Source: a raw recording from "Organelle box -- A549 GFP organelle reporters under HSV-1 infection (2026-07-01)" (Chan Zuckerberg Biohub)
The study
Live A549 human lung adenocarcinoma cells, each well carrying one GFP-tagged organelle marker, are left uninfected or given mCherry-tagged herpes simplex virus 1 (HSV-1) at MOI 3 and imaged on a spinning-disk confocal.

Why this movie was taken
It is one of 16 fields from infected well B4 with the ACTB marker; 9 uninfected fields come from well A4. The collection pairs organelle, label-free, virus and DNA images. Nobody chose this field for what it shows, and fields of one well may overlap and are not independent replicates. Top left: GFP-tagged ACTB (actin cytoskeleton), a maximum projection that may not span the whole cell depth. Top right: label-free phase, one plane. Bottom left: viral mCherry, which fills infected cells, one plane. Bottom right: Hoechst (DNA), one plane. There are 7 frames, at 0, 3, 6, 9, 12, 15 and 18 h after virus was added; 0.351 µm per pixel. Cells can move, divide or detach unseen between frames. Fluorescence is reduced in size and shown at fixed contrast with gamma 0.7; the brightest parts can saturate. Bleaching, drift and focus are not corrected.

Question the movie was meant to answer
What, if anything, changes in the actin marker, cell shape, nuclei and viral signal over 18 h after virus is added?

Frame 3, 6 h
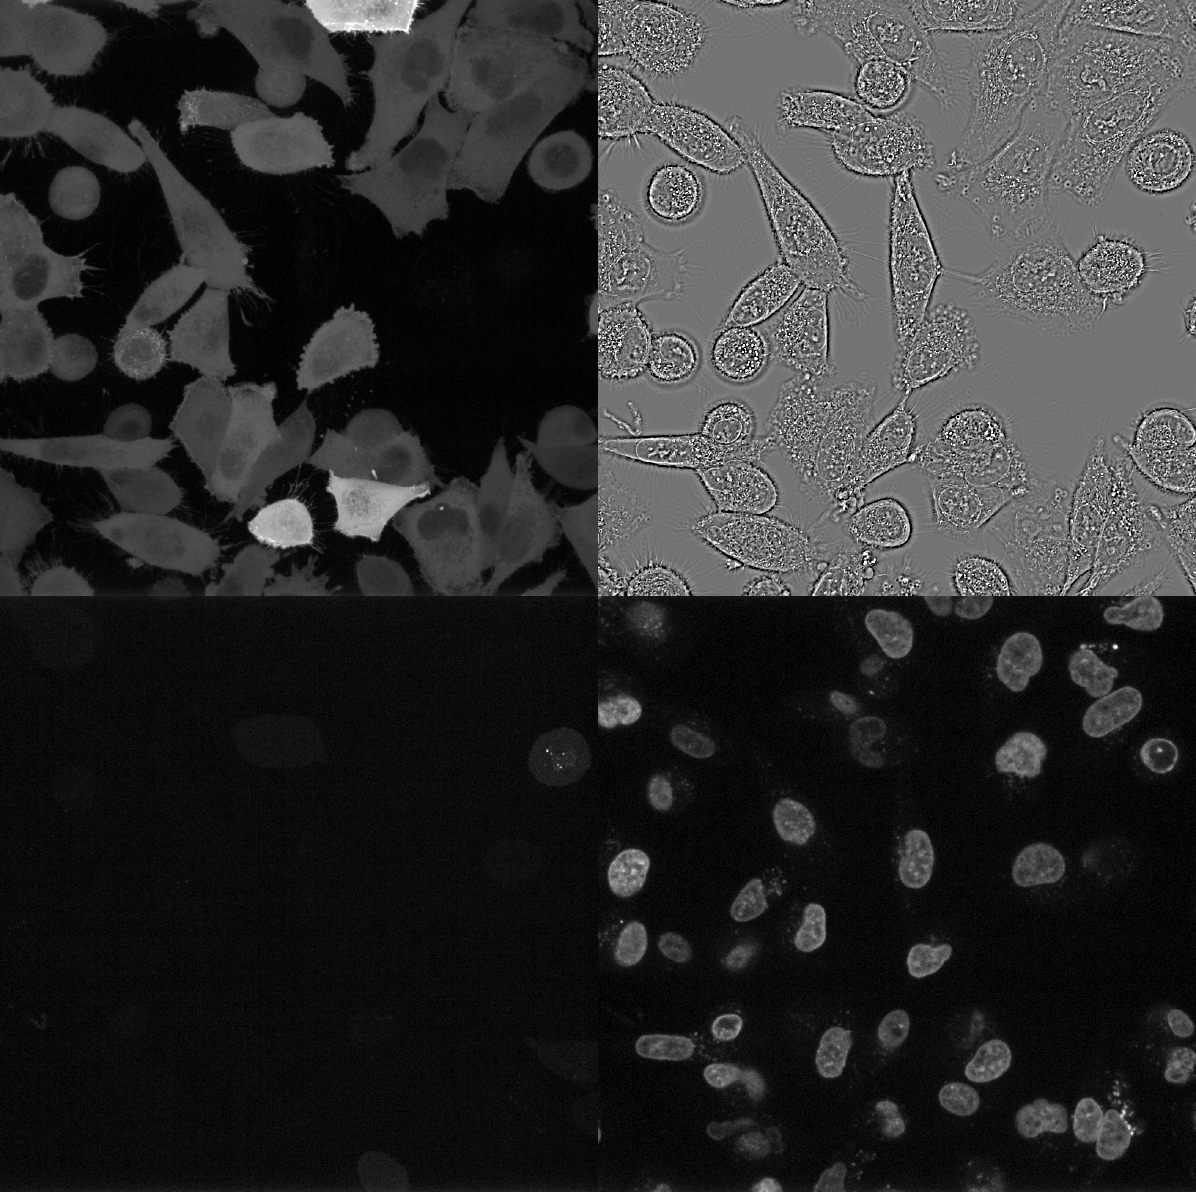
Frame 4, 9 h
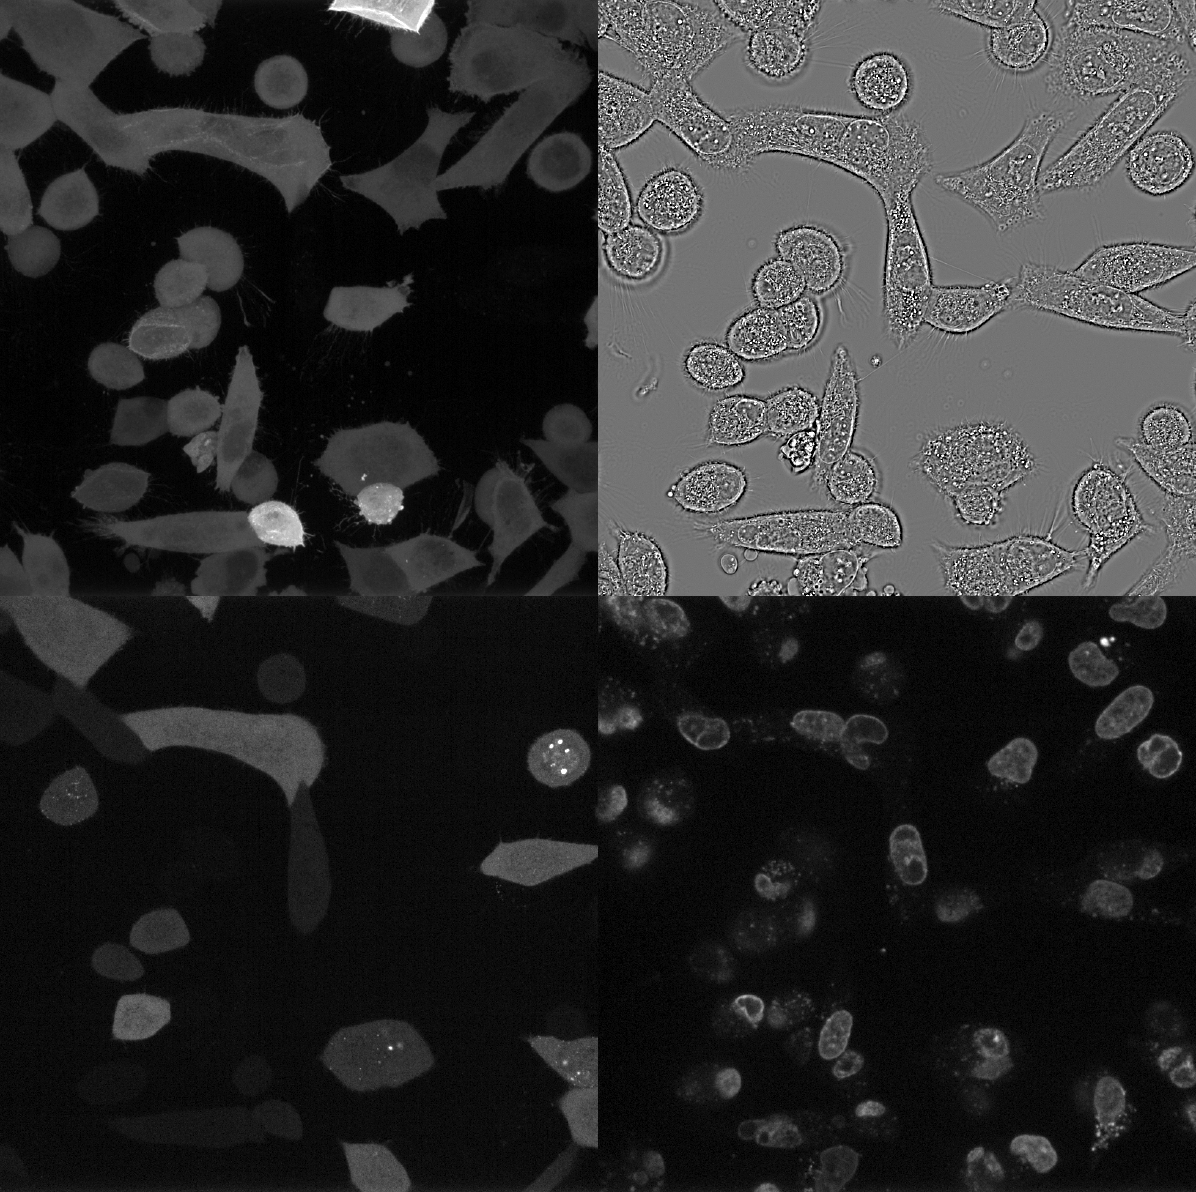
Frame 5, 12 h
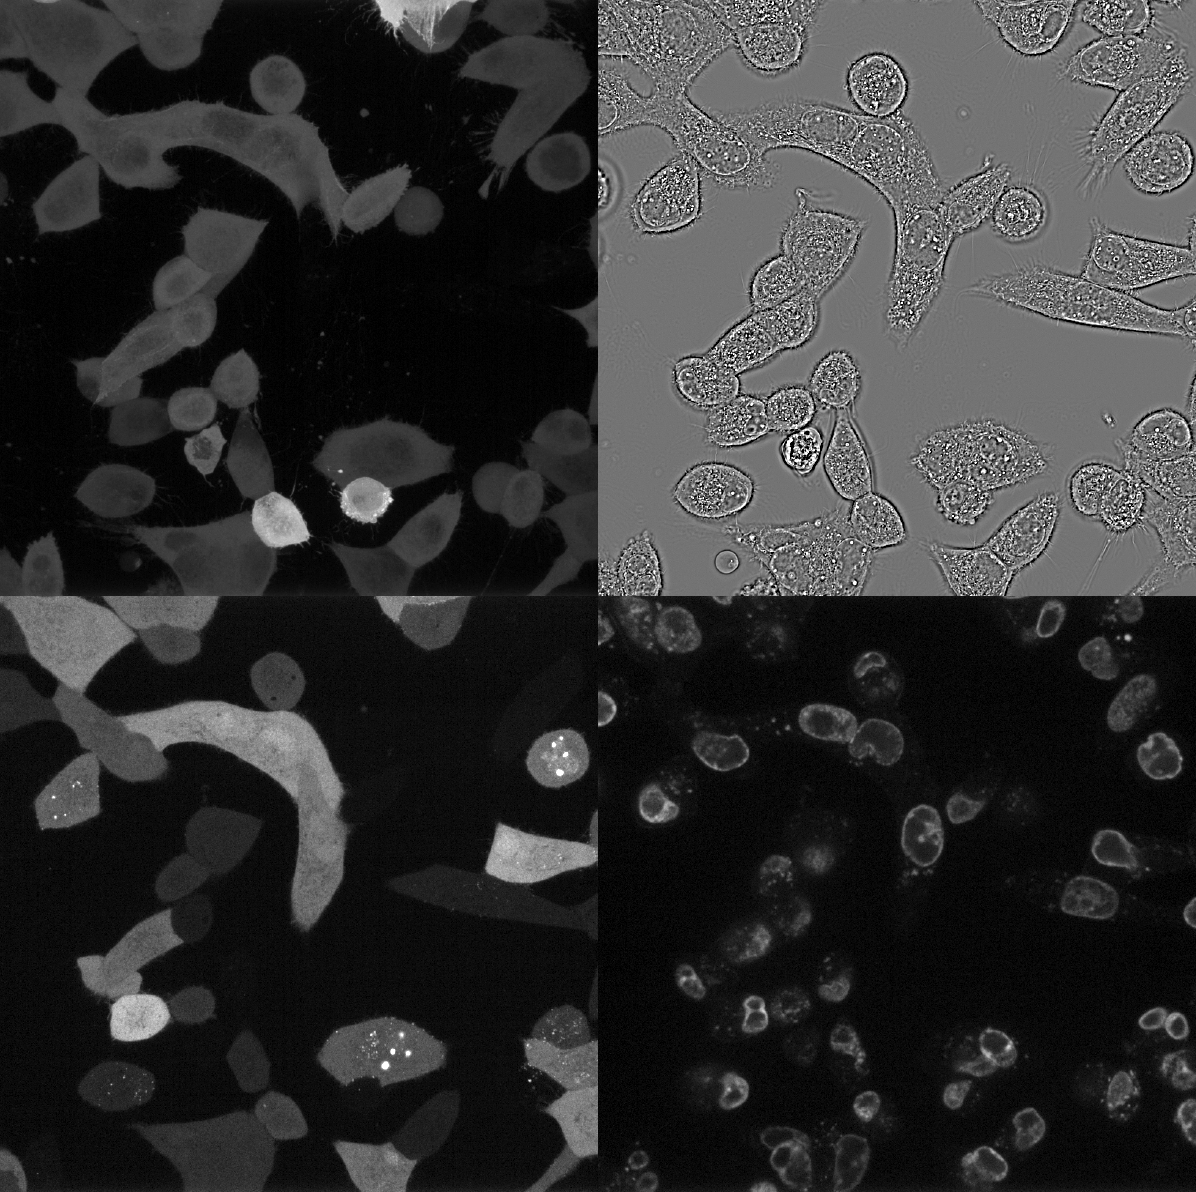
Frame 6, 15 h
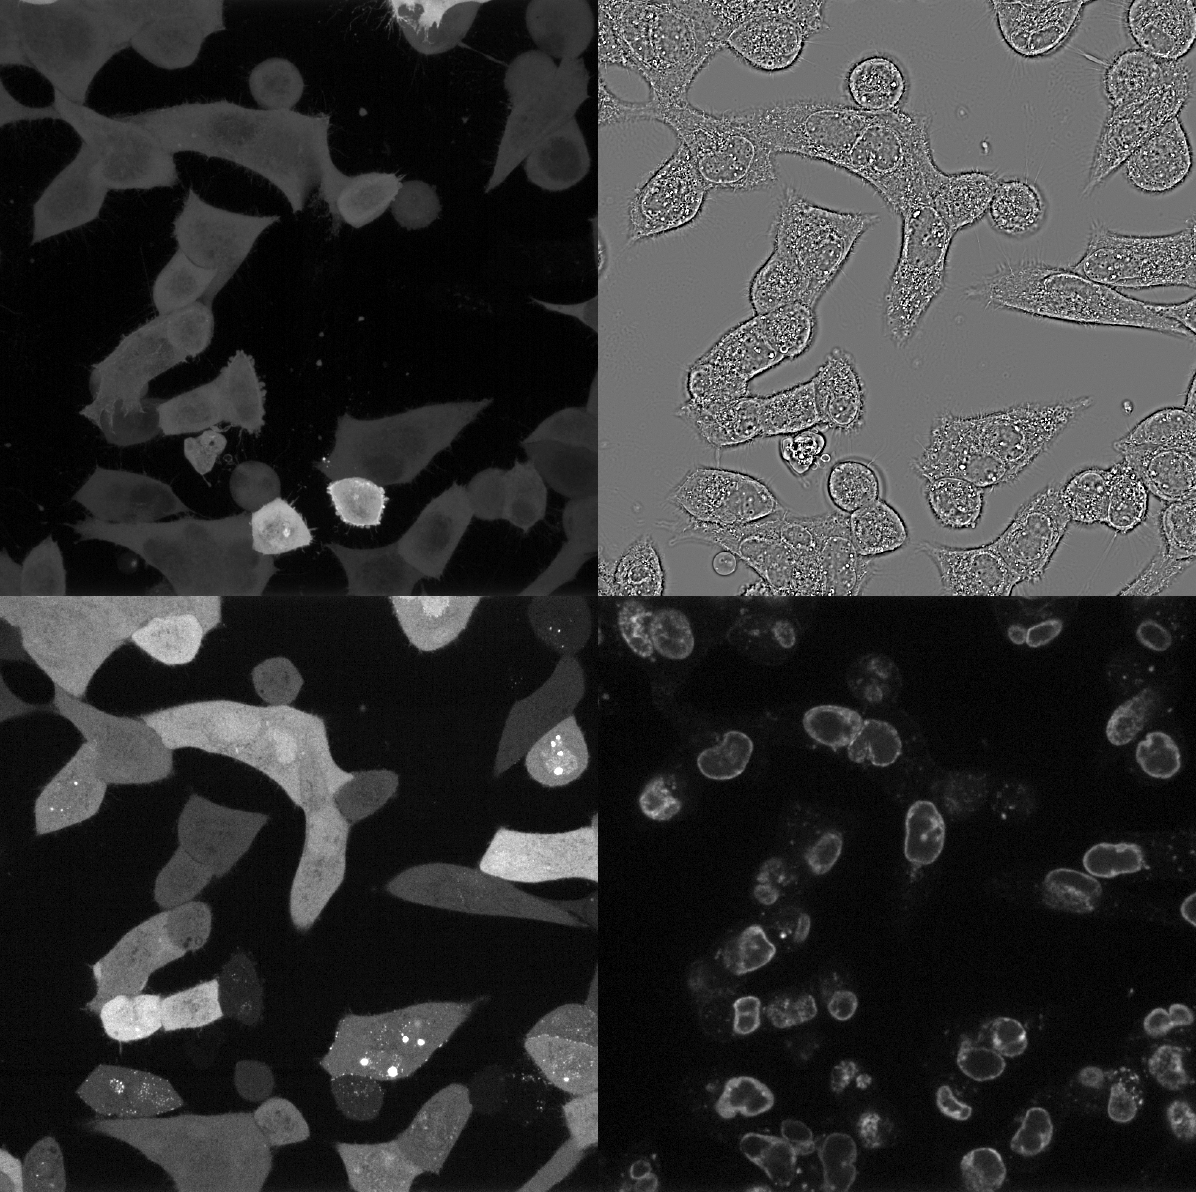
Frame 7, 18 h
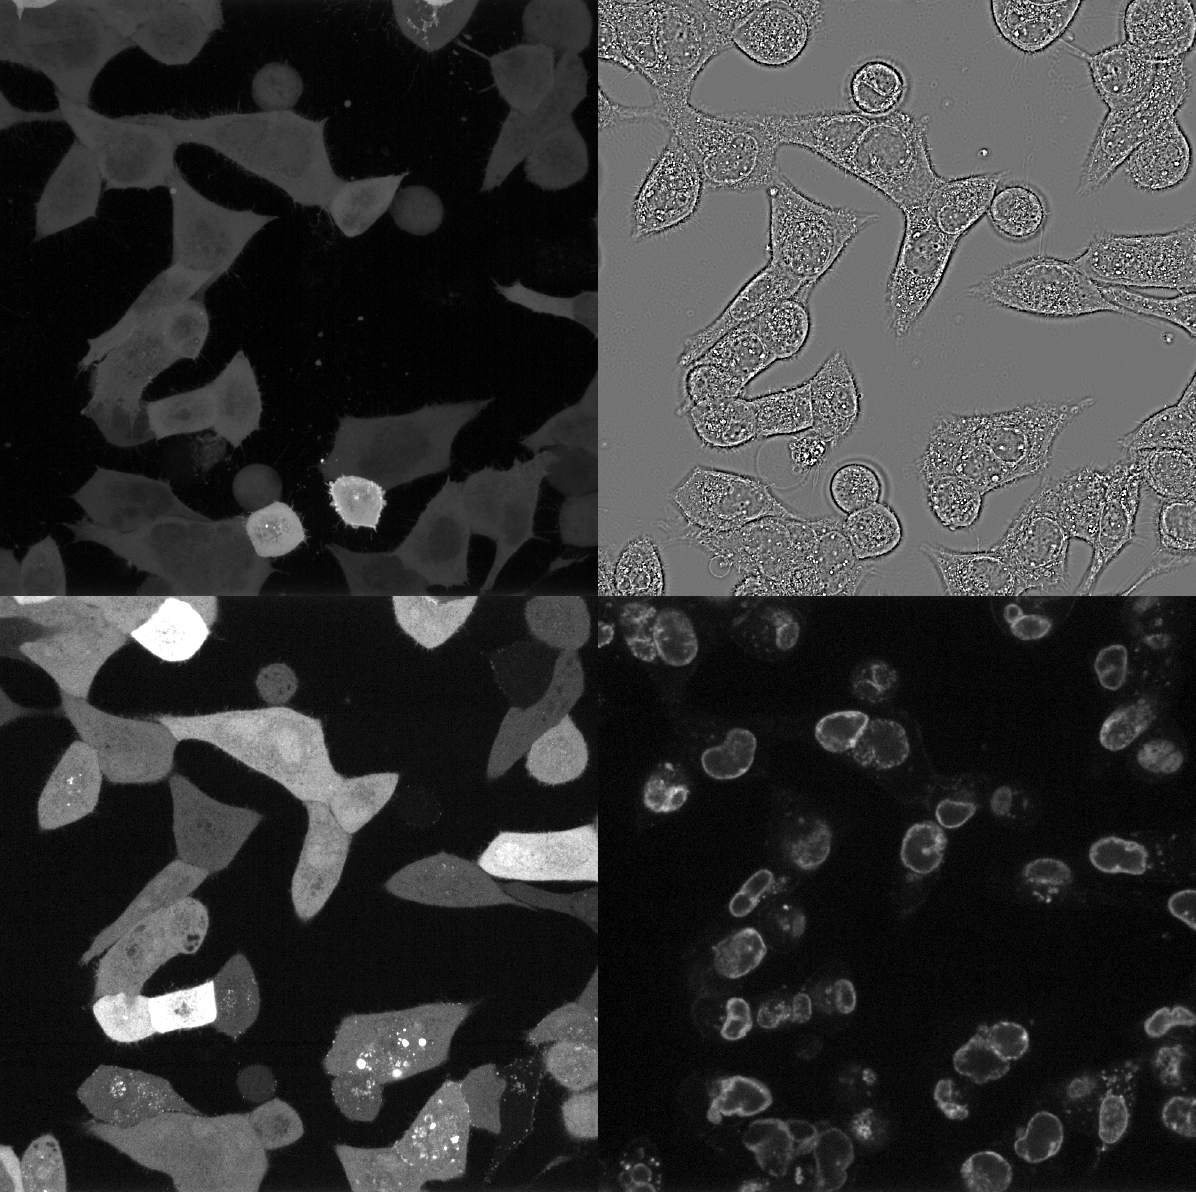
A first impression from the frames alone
Two reporter patterns: dim cytoplasm with large foci, or very bright diffuse mCherry with few foci. Seen: the lower-centre cell holds large bright foci on moderate diffuse mCherry at 12–18 h, whereas the brightest cells are almost evenly filled. Diffuse level therefore does not predict foci. Inference: these may be different infection stages, productive versus stalled programmes, or aggregation of a tagged viral protein; the identity of the tagged product is not given.

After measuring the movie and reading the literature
Clumps of viral red signal vary between cells
About one in five to one in four infected-cell regions gathers the viral red signal into several round clumps, more often over the nucleus than chance; in this field the brightest cells lack them, but in neighbouring fields some very bright cells have them, so there are not two separate cell types.

What cannot be settled comes first: the tagged viral gene is not named, and there are no z-stacks, stains or virus yields, so no cause of the two appearances has been tested.

The first reader's cells are described nearly correctly. The lower-centre cell has 2 to 8 large blobs between 9 and 18 h while its diffuse signal rises from 89 to 270; the long body and right-margin cell reach 500 and 737 with none at 18 h. In the main field no region above 350 has three or more blobs at 18 h. Saturation is not the main reason: pasted blobs are recovered almost always up to 551 and in about 70% of trials at 740-800, but not in the two whitest cells.

The division into two patterns does not generalise. Over three fields at 18 h, three or more blobs occur in 0/21 unsaturated regions below 200, 6/24 at 200-350, 4/18 at 350-550 and 6/10 above 550, although at least two of those six are doubtful overlap edges. This also counts against 'diffuse level does not predict foci': there is a weak positive trend (rho 0.37 at 12 h, 0.26 at 18 h), absent in the main field and at a noise-scaled threshold. Cells change class too. The lower-right neighbour goes from 0 to 1 to 12 blobs, and a round cell loses all foci as its nuclear rim vanishes, showing what a single plane can hide.

Herpesvirus replication empties the nuclear centre and capsids are built there. Blobs are over-represented on nuclei in 15 of 17 focus-bearing regions at 18 h, and in the lower-centre cell they lie in the chromatin-free centre. Many blobs elsewhere are cytoplasmic. Focus-bearing nuclei were more marginated at 12 h (p 0.03), suggesting stage matters, but not at 18 h (p 0.95); 11 of 13 bright focus-free nuclei have raised rim/core ratios, though so do 32% of uninfected ones.

The nearest print is fluorescent VP26 capsid fusions, with nuclear aggregates in a fraction of cells and cytoplasmic capsid dots (PMC3432071). Variable aggregation or assembly of a tagged structural protein is my best reading, about 50%; the strong cytoplasmic fill speaks against a pure capsid fusion. Stage, focal plane and a mixed stock remain open.

The mCherry panel is one plane, not a projection, so stacking cannot have made the foci, but plane choice can hide them, and the fixed display clips the brightest cells. The four infected movies opened come from one well, two showing the same cells: three areas, no independent replicate. Knowing the construct and taking full stacks with VP5 and ICP8 would decide.

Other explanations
1. Saturation or focal plane. Saturation excluded for most cells, true for two at 18 h. Plane: B4_9 blobs matched in the separate B4_12 acquisition 7/11, 28/31, 53/57, 64/70 at 9-18 h, but the plane offset is unknown, and one main-movie cell lost its foci as its nuclear rim vanished. Contributes; as whole explanation about 10%. Needs z-stacks.
2. Infection stage. For: dim regions almost never have foci; focus nuclei were more marginated at 12 h (rim/core 1.46 against 1.06, p 0.03); the neighbour gained foci late. Against: no difference at 18 h (1.22, n=24, against 1.15, n=35, p 0.95), and bright focus-free nuclei are marginated (median 1.37, 11 of 13 >1.1); the long body and right-margin cell stay without lasting foci at 190-740. Sole cause about 15%; contributor likely.
3. Mixed virus stock or variants. Non-fluorescent revertants of VP26-tagged virus are reported; a bright non-aggregating variant would be needed. Untested, about 15%.
4. Free mCherry in lysosomes. Against: nuclear enrichment. May explain cytoplasmic dots; about 10%. Needs a lysosome marker.
5. Productive versus stalled. Bright focus-free cells have marginated nuclei, so are not visibly stalled before replication; late products and yield unmeasured; about 5-10%.
6. Bleed-through: no local GFP or phase excess at nuclear foci; weak local Hoechst excess in 4 of 6 field-times (median z -0.29 to +0.54), no foci in uninfected cells. Under 3%.

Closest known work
Nearest, PMC3432071 (opened): fluorescent VP26 HSV-1 gives large nuclear aggregates in a fraction of cells and cytoplasmic capsid dots; aggregates are not replication compartments and often contain no capsids. Same: nuclear round foci, dots, heterogeneity, rise with time. Different: mainly Vero/RPE cells, mostly fixed, signal mainly nuclear. Left as new: only that, live in A549 with this unidentified mCherry virus, some very bright cells stay without large foci while intermediate cells have them.
PMC5977239 (opened in part): monomeric tags reduce but do not eliminate aggregates; reversion to non-fluorescent virus; some rounded cells fluoresce without distinct puncta. HSV-2, mNeonGreen.
PMC6570482 (opened in part): variable timing, level and ICP4 localisation between HSV-1-infected cells. Not a structural tag.
PMC12716837 (opened in part): cells progress through assembly at different rates.
PMC2913958 (not opened; abstract): VP26 mutation and nuclear capsid aggregation.

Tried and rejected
Low-threshold peak counts per area picked up shot noise in bright cells. B4_12 excluded from pooling (same cells as B4_9). First segmentation failed, rewritten; some regions merge touching cells, including B4_14 region 14 (diffuse 662, 66 blobs), which also exceeds the 5% saturation cut in a check and is no longer used as a single-cell counter-example. Pooled nuclear count (128/222 at 18 h, 80.7 expected) is dominated by B4_14 (137 foci), so replaced by the per-region test. Phase-dense match seen by eye was not supported by local z. Large blobs (>=40 px) in B4_9 at 18 h were only 7/15 nuclear against 4.7 expected. Rim/core is a weak measure: 32% of uninfected nuclei at 18 h exceed 1.1.

